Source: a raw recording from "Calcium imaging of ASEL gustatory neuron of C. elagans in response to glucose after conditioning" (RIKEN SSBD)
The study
Adult worms were fed overnight on NaCl-free plates with 100 mM glucose (conditioned) or without it (naive). Each was then held in a microfluidic device while glucose at the nose was stepped down and back up. Groups are naive wild type, conditioned wild type and conditioned unc-13(e51), a mutant defective in synaptic transmission.

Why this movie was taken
It is one of several recordings of the naive wild-type control group. The head of one adult is shown, with the FRET calcium indicator YC2.60 in ASEL. Three panels show the same field: CFP (left), YFP (middle; same grey scale, gamma 0.65) and YFP/CFP ratio (right), from blue (1.5 or less, lower calcium) to red (3.2 or more, higher calcium), with brightness following total fluorescence. Colour at dim edges or in autofluorescent tissue is not a calcium readout, and movement and focus also change brightness. 241 frames, about 0.545 s apart, 0 to about 131 s; 0.4 µm per pixel. Glucose starts at 15 mM, drops to 0 mM at about frame 101 (55 s) and returns to 15 mM at about frame 201 (109 s); these switch times are inferred from the protocol. Channels were aligned, background-subtracted and smoothed, with no motion, bleaching or bleed-through correction.

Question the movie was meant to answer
Does the YFP/CFP ratio in ASEL of a naive wild-type worm change when glucose is removed or returned, and if so when and in which direction?

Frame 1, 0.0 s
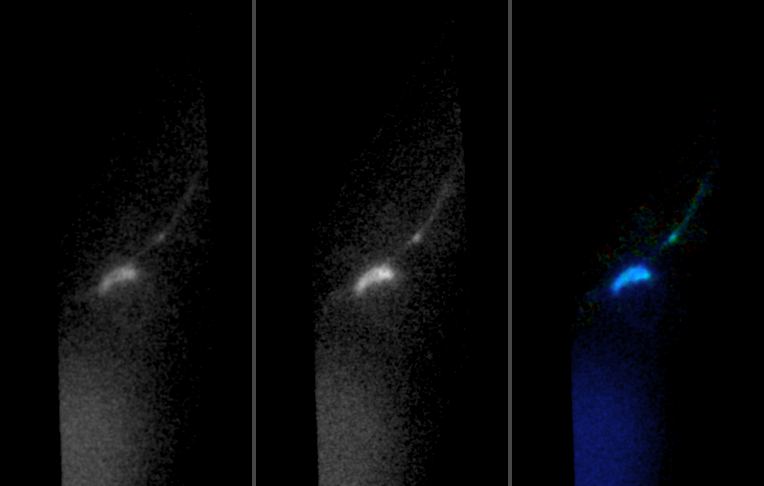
ASEL is the left member of the ASE pair of taste neurons. Its dendrite ends in a cilium exposed to the outside at the nose, and its axon joins the nerve ring. Other work on salt sensing shows that ASEL is excited by rises in NaCl: receptor guanylyl cyclases in the cilium make cGMP, cGMP-gated TAX-2/TAX-4 channels open, and depolarisation brings calcium into the cell body. Whether glucose engages this route, another receptor, or reaches ASEL through other neurons is open here. In YC2.60, calcium-bound calmodulin wraps the M13 peptide and brings CFP and YFP closer, so energy transfer and the YFP/CFP ratio rise.

This naive worm has been under 15 mM glucose, and no step has come yet. ASEL appears to rest at fairly low calcium: its elongated cell body is bright in both CFP and YFP, and its ratio lies in the lower part of the scale. A thin process with a bright swelling, probably the dendrite running toward the nose, shows a somewhat higher ratio, but it is too dim to establish a real calcium gradient. The broad glow away from the neuron is probably tissue autofluorescence. One frame cannot show whether this baseline is steady; the next 55 s will test that before glucose is removed.

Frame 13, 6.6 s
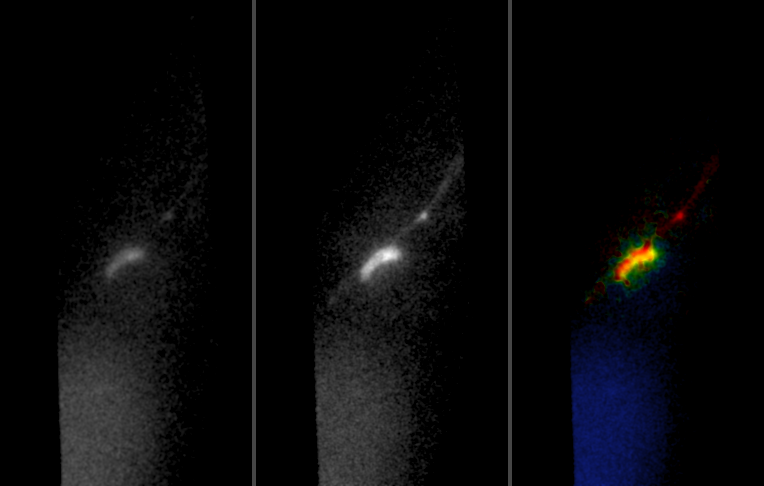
ASEL fires up a large calcium rise while the nose should still be in constant 15 mM glucose. The cell body stays near its starting level for about 2 s, begins to climb by 3.3 s, rises most steeply between 4.4 and 5.5 s, and is near the top of the ratio scale by 6.6 s. CFP dims while YFP brightens in the same cell body, as expected when YC2.60 binds calcium; movement or focus loss would tend to change both together, and the surrounding autofluorescence barely changes. The dendrite's ratio rises too, but its dim signal cannot show whether calcium rose there first.

Depolarisation probably opened voltage-gated calcium channels throughout the neuron. The trigger is unknown: spontaneous activity, synaptic input, the onset of excitation light, a flow disturbance, or a solution change if the inferred timing is wrong. The low starting level was therefore not a steady baseline, and later changes must be judged against this pre-step activity.

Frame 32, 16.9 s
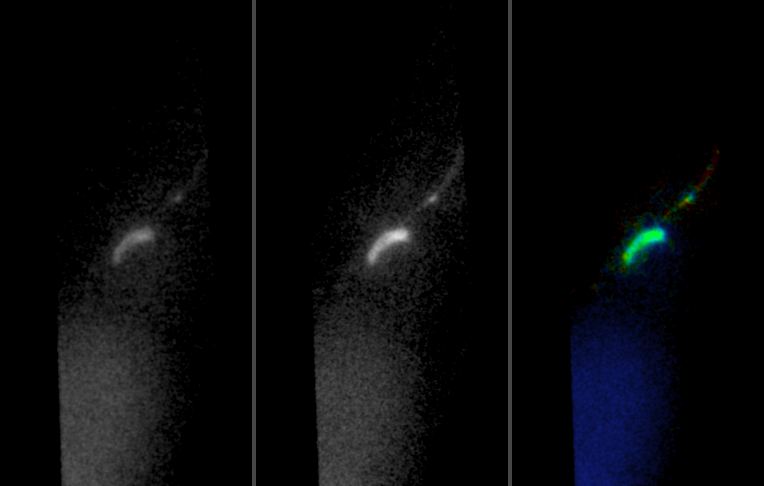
ASEL is now clearing the calcium that entered during its early rise, with no glucose step due in this interval. The cell body's ratio falls from near the top of the scale at 6.6 s to the middle by about 10-12 s, then declines more slowly to lower-middle values by 16.9 s. CFP partly recovers as YFP dims, the reverse of the rise, as expected when calcium leaves YC2.60. YFP bleaching could add a slow downward drift, but is unlikely to explain the faster early fall. The worm's slight shift should not produce these opposite changes.

Voltage-gated channels have probably closed or inactivated, letting calcium pumps in the plasma membrane and endoplasmic reticulum outpace entry. The sensor's high affinity may prolong the tail. The dendritic swelling also falls, so the decline is not confined to the cell body. Recovery under presumably constant glucose makes this a transient rather than a sustained response, but does not separate adaptation from the end of a brief trigger. The ratio is still settling.

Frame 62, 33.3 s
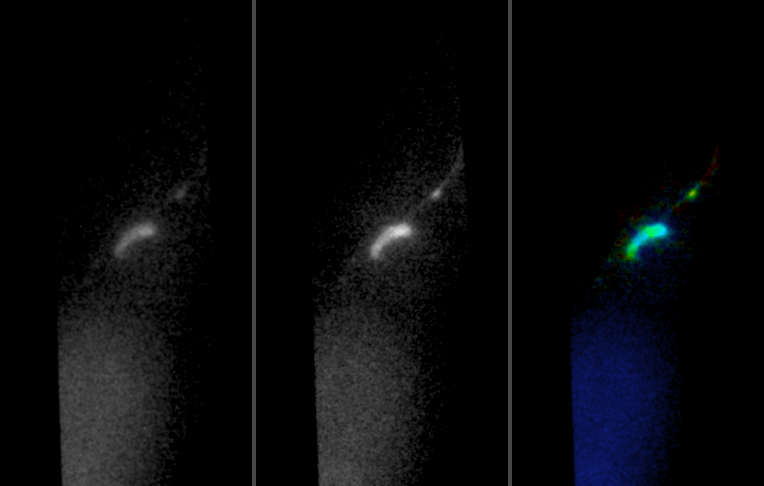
ASEL stops recovering partway and holds a slightly raised calcium level, with no second large transient while glucose presumably stays at 15 mM. The cell body's ratio dips to about 1.95 by 20.7 s, climbs back to a fluctuating 2.15-2.3 from 22 to 30 s, then falls to about 1.9 at 32.8 s and 2.0 at 33.3 s. Even these dips stay above the opening level of about 1.75, so recovery is incomplete. The broad rise between the dips is far weaker than the early transient, but it lasts about 8 s, longer than frame-to-frame flicker, so weak calcium entry is likely. CFP and YFP swing too little to prove it. Uneven ratios along the cell body and flicker in the dim dendritic swelling are not evidence of local calcium signals.

Residual entry is probably a little higher than at the start and close to balance with pumping, so steady glucose does not hold ASEL at high calcium but does not keep it silent either. YFP bleaching would lower the ratio and cannot create this plateau. Glucose removal is still about 22 s away, and ASEL has yet to show a steady reference level.

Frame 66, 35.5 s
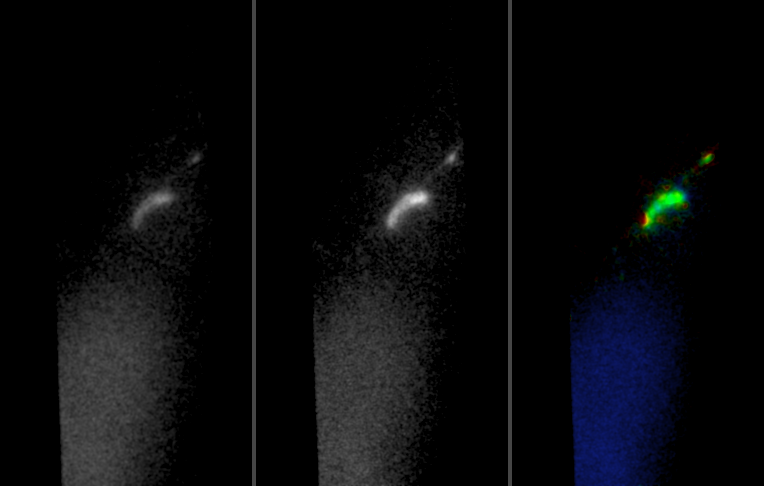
ASEL's calcium climbs out of its brief dip, still about 20 s before glucose removal is due, and regains rather than clearly exceeds the level it held at 25-30 s. The cell body's ratio rises from about 2.0 to 2.3, just below the middle of the scale, unevenly at first and more clearly by 34.9-35.5 s. CFP dims by about a tenth while YFP hardly changes, which fits weak calcium binding to YC2.60 but is less convincing than the opposite swing of the early transient.

The worm also moves: ASEL's cell body and dendrite and the nearby autofluorescent tissue shift together toward the presumed nose side, mostly after 34.4 s. The very high ratio at the trailing end of the cell body, with a low-ratio fringe at the leading end, is probably a mismatch between channels during movement rather than local calcium entry. The ratio had begun to rise before most of this shift, so movement may not explain it all. Weak voltage-gated calcium entry, spontaneous or linked to the head movement, is possible; calcium in this worm is fluctuating around a raised level rather than resting.

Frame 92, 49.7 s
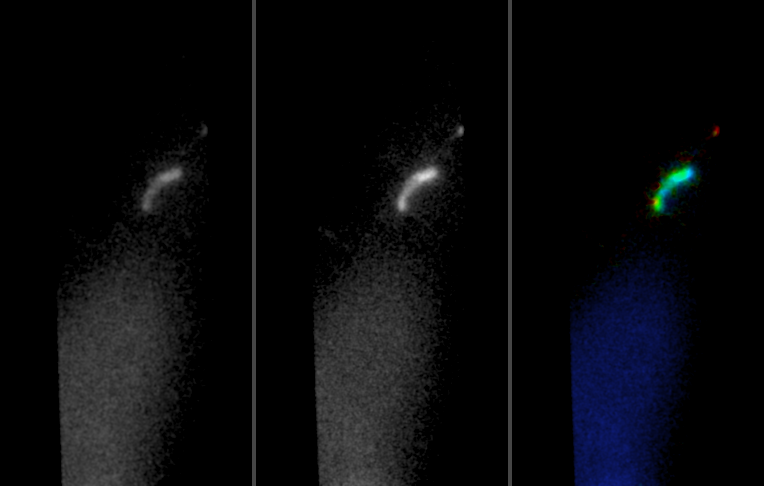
ASEL's calcium keeps fluctuating weakly, with no large transient, before glucose removal. The cell body's ratio swings between about 2.0 and 2.4: it dips at 36-37 s, touches just above the middle of the scale at 37.7 s, dips briefly at 39.3 s, is 2.25 again at 40.4 s, falls to 2.0 at 42.0-42.6 s, and recovers to 2.2-2.3 from 43.7 to 47.5 s. That recovery lasts about 4 s at nearly the level of 40 s, so it deserves the same weight as the earlier swing. Only by 49.7 s does the ratio ease back toward 2.0.

The head slides back and forth throughout, but its position alone does not set the ratio: it is raised at 40.4 s with the head drawn back, and lower at 49.7 s although the head is far forward, as at 37.7 s. Forward slides around 41 and 46 s bring no rise. A real, weak calcium signal is therefore likely, though movement may contribute to the quick dips. The high ratios at the trailing end of the cell body and in the dim dendritic swelling at 49.7 s are probably motion artefacts.

Weak voltage-gated entry probably comes and goes against steady pumping. With removal due in about 5 s, a step response must exceed these fluctuations of about 0.4 ratio units.

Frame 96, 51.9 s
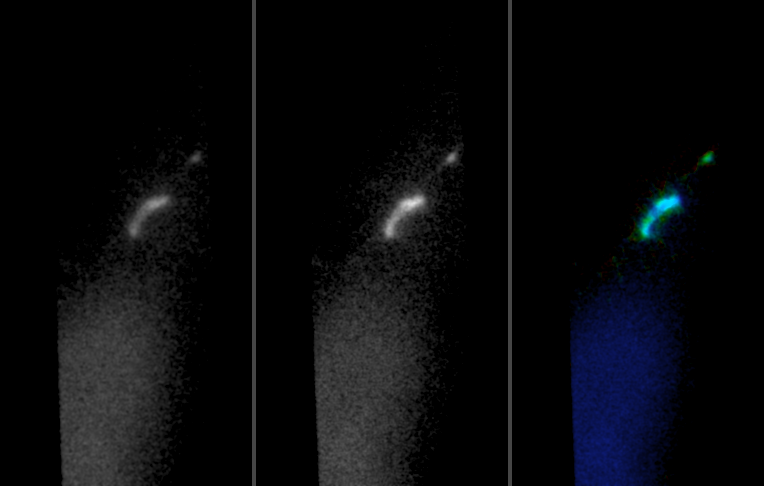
ASEL settles to its lowest calcium since the opening seconds, about 3 s before glucose is due to be removed. The half of the cell body nearer the dendrite is slightly raised at 50.2-50.8 s, then eases to the same lower-scale ratio as the rest by 51.3-51.9 s. The whole cell body falls from about 2.05 to 1.9, close to the opening level of about 1.75. Each step is small, but the fall is steady and exceeds frame-to-frame flicker, which fits the last of the raised calcium being pumped out with little voltage-gated entry left.

The head draws back from the nose side, mostly before 50.8 s. The high ratio at the trailing end of the cell body is gone by 50.2 s, and the dendritic swelling falls from near the top of the scale to about the middle as motion slows. Both changes support the earlier reading that these were motion artefacts, since local calcium would probably not clear from one end of the cell body within half a second. The low, even ratio is a useful pre-step reference, though a brief one.

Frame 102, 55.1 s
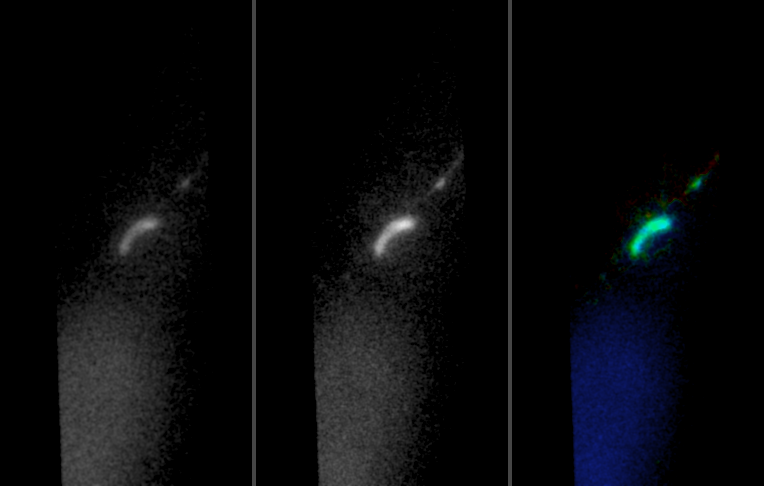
ASEL begins another calcium rise just as glucose is due to be removed. Its cell body stays low through 54.6 s, drifting down to about 1.8 around 53.5-54.6 s, so calcium was not already climbing before the step. At 55.1 s the ratio jumps by about 0.2 along the whole cell body, with CFP dimmer and YFP slightly brighter, as calcium binding to YC2.60 would produce.

The worm's head keeps sliding back from the nose side, a little more in the last half second. Motion could add to the jump, but the rise spans the cell body rather than sitting at one end as in the earlier artefacts, and autofluorescent tissue does not change.

Voltage-gated channels are probably opening. One worm could do this by chance, but matching recordings from three other naive worms, one conditioned worm and one conditioned unc-13 worm also turn upward within about half a second of this moment. That makes a response to the solution change far more likely than another spontaneous event, and supports the inferred switch time. Loss of glucose itself and an accompanying osmotic or flow change are still not separated.

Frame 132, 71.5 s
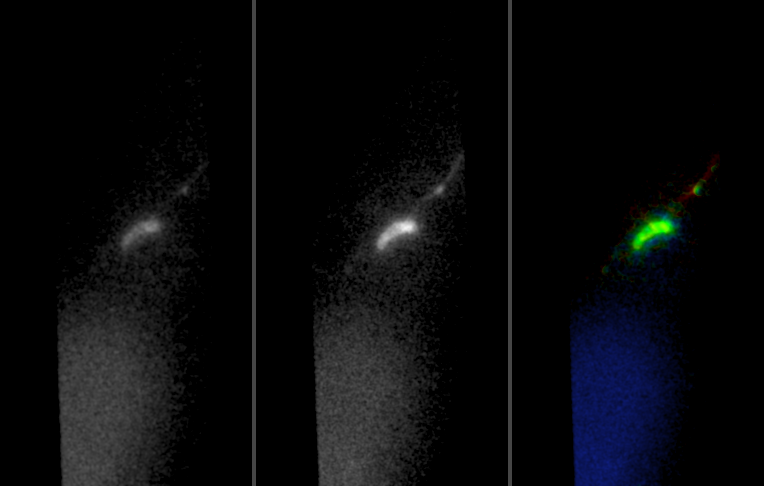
ASEL mounts a large calcium rise at the inferred glucose removal, confirming that the small jump at 55.1 s was its onset. The cell body's ratio climbs from about 1.85 at 54.6 s to a peak near 2.9 at 57.3-57.9 s, with CFP dimmer and YFP brighter. It stays high at 60.6 s, eases from about 63 s and is just above the middle of the scale by 71.5 s, still above the pre-step level. The head is nearly still during the climb and the autofluorescence is steady, so motion cannot explain the rise, though patchiness within the cell body is not reliable.

Strong voltage-gated entry probably drove the climb. The decline is slower than after the early transient, suggesting that weaker entry continues against the pumps while glucose is absent. Excitation by removal is opposite in sign to ASEL's response to NaCl, which rises with concentration (PMC6401061), so glucose probably acts on ASEL in a different way. A conditioned unc-13 worm also rises at this moment, so UNC-13-dependent synaptic release is probably not essential after conditioning; naive worms were not tested that way. Because three other naive worms rise at the same moment, coincidence with spontaneous activity is unlikely, although an osmotic or flow effect remains possible.

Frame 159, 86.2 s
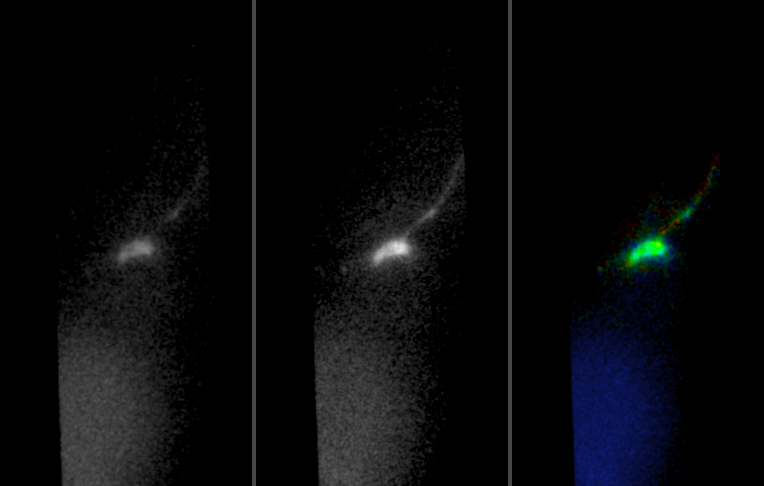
ASEL is still clearing calcium from the rise at glucose removal, but only slowly. Its cell body's ratio eases from the middle of the scale at 71.5 s to slightly below it by 76.4 s, then hovers around 2.2-2.3: a dip at 81-83 s is reversed for about 2 s around 84 s, and 86.2 s is again slightly below the middle. These late ups and downs are weak and at most hint at small calcium entry. The head moves toward the nose side at 74.2 s and then draws back, which probably explains the brief high ratio at the cell body's trailing end.

The difference from the early transient lies in speed. Calcium took about 18 s to fall halfway here, against about 5 s then. The level finally reached is not distinctive: ASEL also hovered around 2.2 for many seconds after the early transient, in constant glucose. Prolonged voltage-gated entry probably slowed this decline, since slow sensor unbinding alone should have prolonged both similarly. Two of three other naive worms also fall slowly after removal, taking about 10 and 18 s to reach half, which favours a prolonged removal response. YFP bleaching would lower the ratio, so it cannot create the slow phase.

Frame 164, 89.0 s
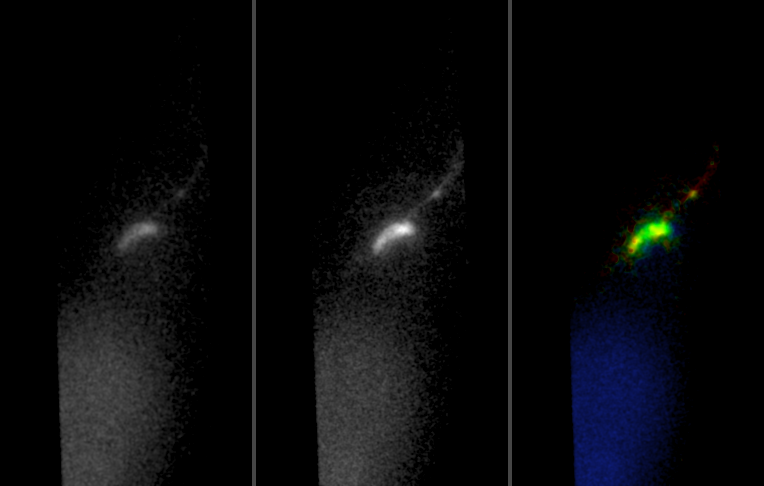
ASEL probably begins another calcium rise about 33 s after the inferred glucose removal, and about 20 s before glucose is due back. Its cell body first dips to lower-middle ratios by 87.3 s, then climbs from 88.4 s to slightly above the middle at 89.0 s. CFP dims while YFP stays bright or brightens slightly, as expected when YC2.60 binds calcium.

The worm's head draws back slightly until 87.3 s, then slides toward the nose side as the ratio climbs. Channel mismatch probably explains the highest values at the trailing end and perhaps some of the dip, but the later rise spans the cell body while the autofluorescence is steady. The modest rise at 35.5 s also came with forward movement, but forward slides around 41, 46 and 59 s brought no rise, so a link between ASEL's calcium and head movement is weak at best.

Weak voltage-gated entry is probably resuming. With no step scheduled, spontaneous activity or input from other neurons is the likelier trigger, and the slow decline after removal can no longer be followed undisturbed.

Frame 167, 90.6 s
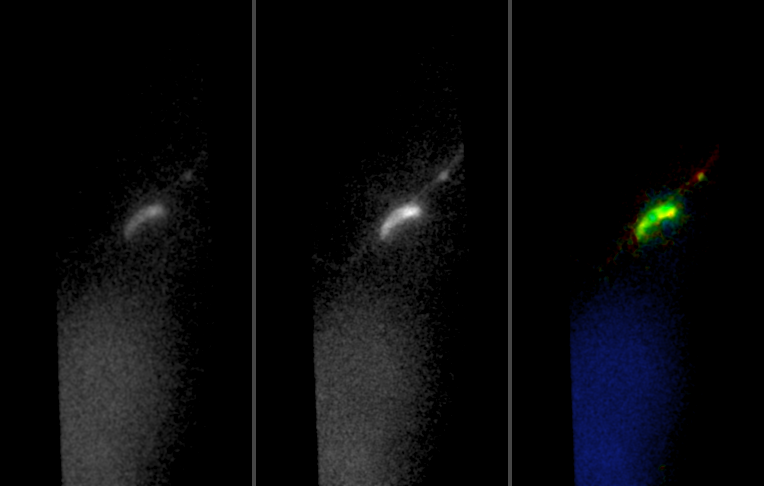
ASEL holds the modest calcium rise that began at 88.4 s, with no sign of it growing into a large transient like the one at glucose removal. The cell body's ratio edges up by 89.5 s, then stays slightly above the middle of the scale through 90.6 s. CFP and YFP show no further clear opposite swing, so calcium entry and pumping are probably near balance again at this slightly higher level.

The worm's head keeps sliding toward the nose side, fastest before 89.5 s and more slowly afterwards. The ratio stays up along most of the cell body as the movement slows, which makes a real, weak calcium signal more likely than a pure motion effect. The very high ratio at the trailing end at 90.1 s has mostly gone half a second later, and the dim dendritic swelling flickers too, so neither is evidence of local calcium.

Glucose should still be absent, so no scheduled step explains this rise; spontaneous activity or input linked to head movement remains possible.

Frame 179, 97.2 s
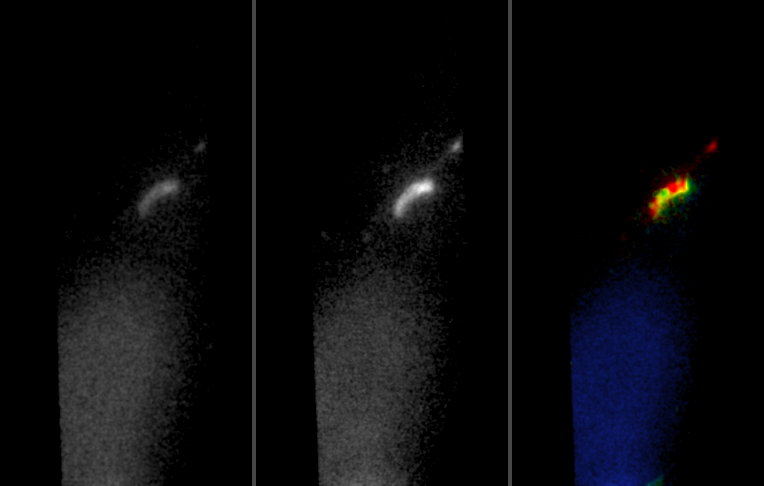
ASEL turns its modest calcium rise into a large one, about 12 s before glucose is due back, so the plateau I described at 90.6 s was only a pause in the climb. The cell body's ratio passes from just above the middle of the scale to the upper part by 91.7-92.8 s and nears the top in places by 93.9 s. It dips slightly at 95.0 s, then stays high through 97.2 s. CFP dims while YFP stays bright, as expected when YC2.60 binds calcium.

The worm's head edges toward the nose side, draws back by 95.0 s, then moves well forward by 97.2 s. The ratio is high at 96.1 s with the head drawn back, so position alone cannot explain it, although patches within the cell body remain unreliable.

Voltage-gated entry has probably outpaced pumping again, building more gradually than in the early transient. No step is scheduled, so ASEL can reach high calcium unprompted while glucose is absent. Two other naive worms also show unscheduled rises in this period, starting around 93 and 95 s, so such activity is common in this group without being locked to a step. It leaves a poor baseline for glucose return.

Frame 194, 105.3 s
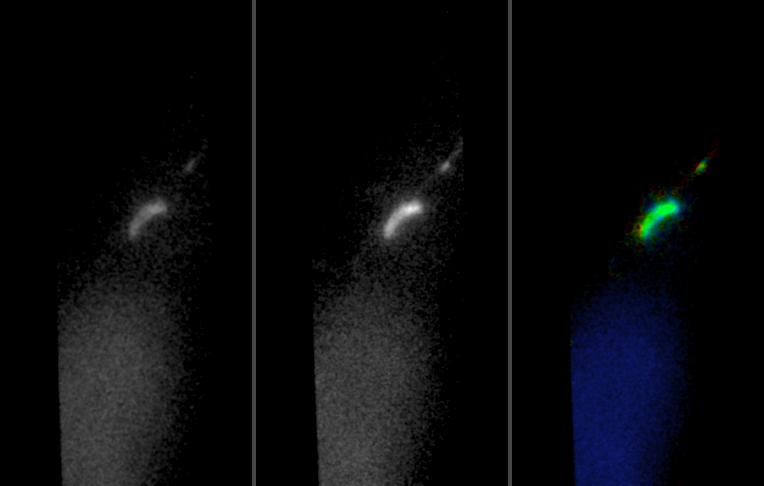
ASEL peaks and then quickly clears calcium, about 4 s before glucose is due back. The cell body's ratio climbs to the top of the scale at 98.2 s and stays near it at 99.9 s. It then falls through the upper-middle range at 101.5-102.6 s to the middle or just below by 105.3 s. CFP brightens as YFP dims, as expected when calcium leaves YC2.60, and the dendritic swelling's ratio falls too.

The worm's head is furthest forward near the peak and draws back during the fall. Movement may exaggerate the change or accompany the neuron's activity, but the opposite CFP and YFP changes make a real calcium fall likely.

Voltage-gated entry has probably shut down, leaving pumps dominant. The fall is about as fast as after the early transient, so absence of glucose does not by itself slow clearance; this weakens my earlier link between glucose absence and the slow tail after 60 s. ASEL may still be declining when glucose returns.

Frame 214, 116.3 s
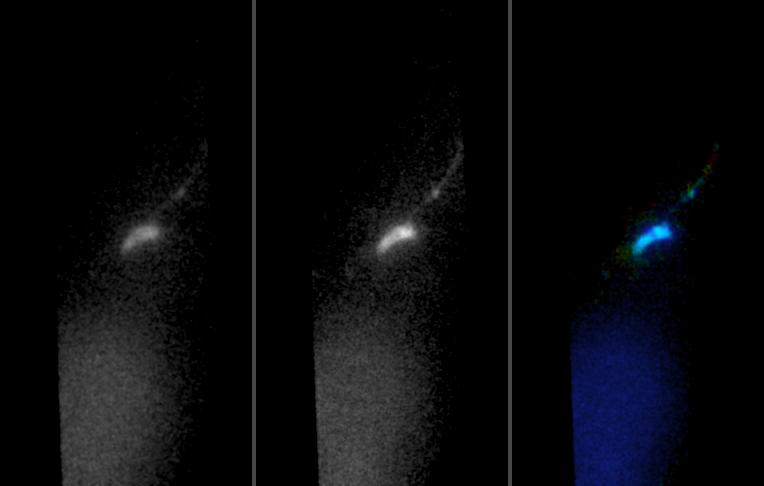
ASEL goes on clearing calcium through the inferred return of glucose at 109 s, and shows no rise in the 7 s that follow. The cell body's ratio eases from slightly below the middle of the scale at 105.3 s to lower-middle values, about 2.1, by 107.0 s and is almost level up to 109.7 s. It then drops to about 1.9 by 110.3-110.8 s and reaches 1.8, its opening level, by 116.3 s. CFP brightens while YFP does not, as expected when calcium leaves YC2.60. The head draws back, moves forward around 112-115 s and draws back again, yet the ratio keeps drifting down, so position does not set it.

Pumps probably still outpace a small residual entry. The drop just after the switch could mean that returning glucose shuts off excitation, mirroring the rise on removal. But ASEL was already recovering from its unprompted rise, and the drop is only about 0.15, so continued recovery explains it equally well in this worm. Another naive worm, steady before the switch, starts to fall at the same moment, which supports the shut-off reading, but two others show no clear break. An excitatory response to glucose return is not seen.

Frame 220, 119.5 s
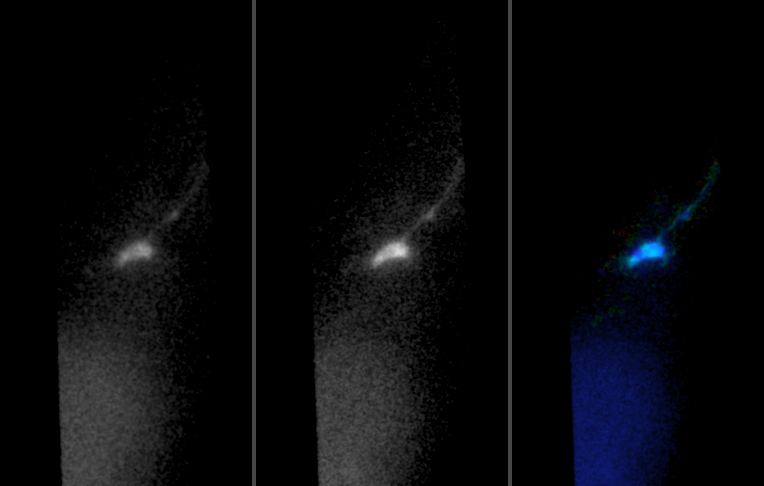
ASEL settles to low calcium about 10 s after glucose is due back, still with no sign of excitation. The cell body's ratio is already in the lower part of the scale at 116.3 s and drifts only slightly lower by 119.5 s. The dim dendritic swelling also ends low, although its flicker makes it weak evidence. CFP and YFP show no clear opposite swing, so this last decline could be residual calcium being pumped out, a little YFP bleaching, or noise.

The worm's head draws back from the nose side throughout. The two modest rises at 35.5 and 89.0 s began with forward movement, so quiet during withdrawal is compatible with a link between ASEL activity and head movement, but does not establish one.

Voltage-gated entry is probably minimal again. The low level argues against a prompt calcium rise on glucose return. It cannot show active inhibition, because ASEL also reached similarly low levels before removal, in constant glucose.

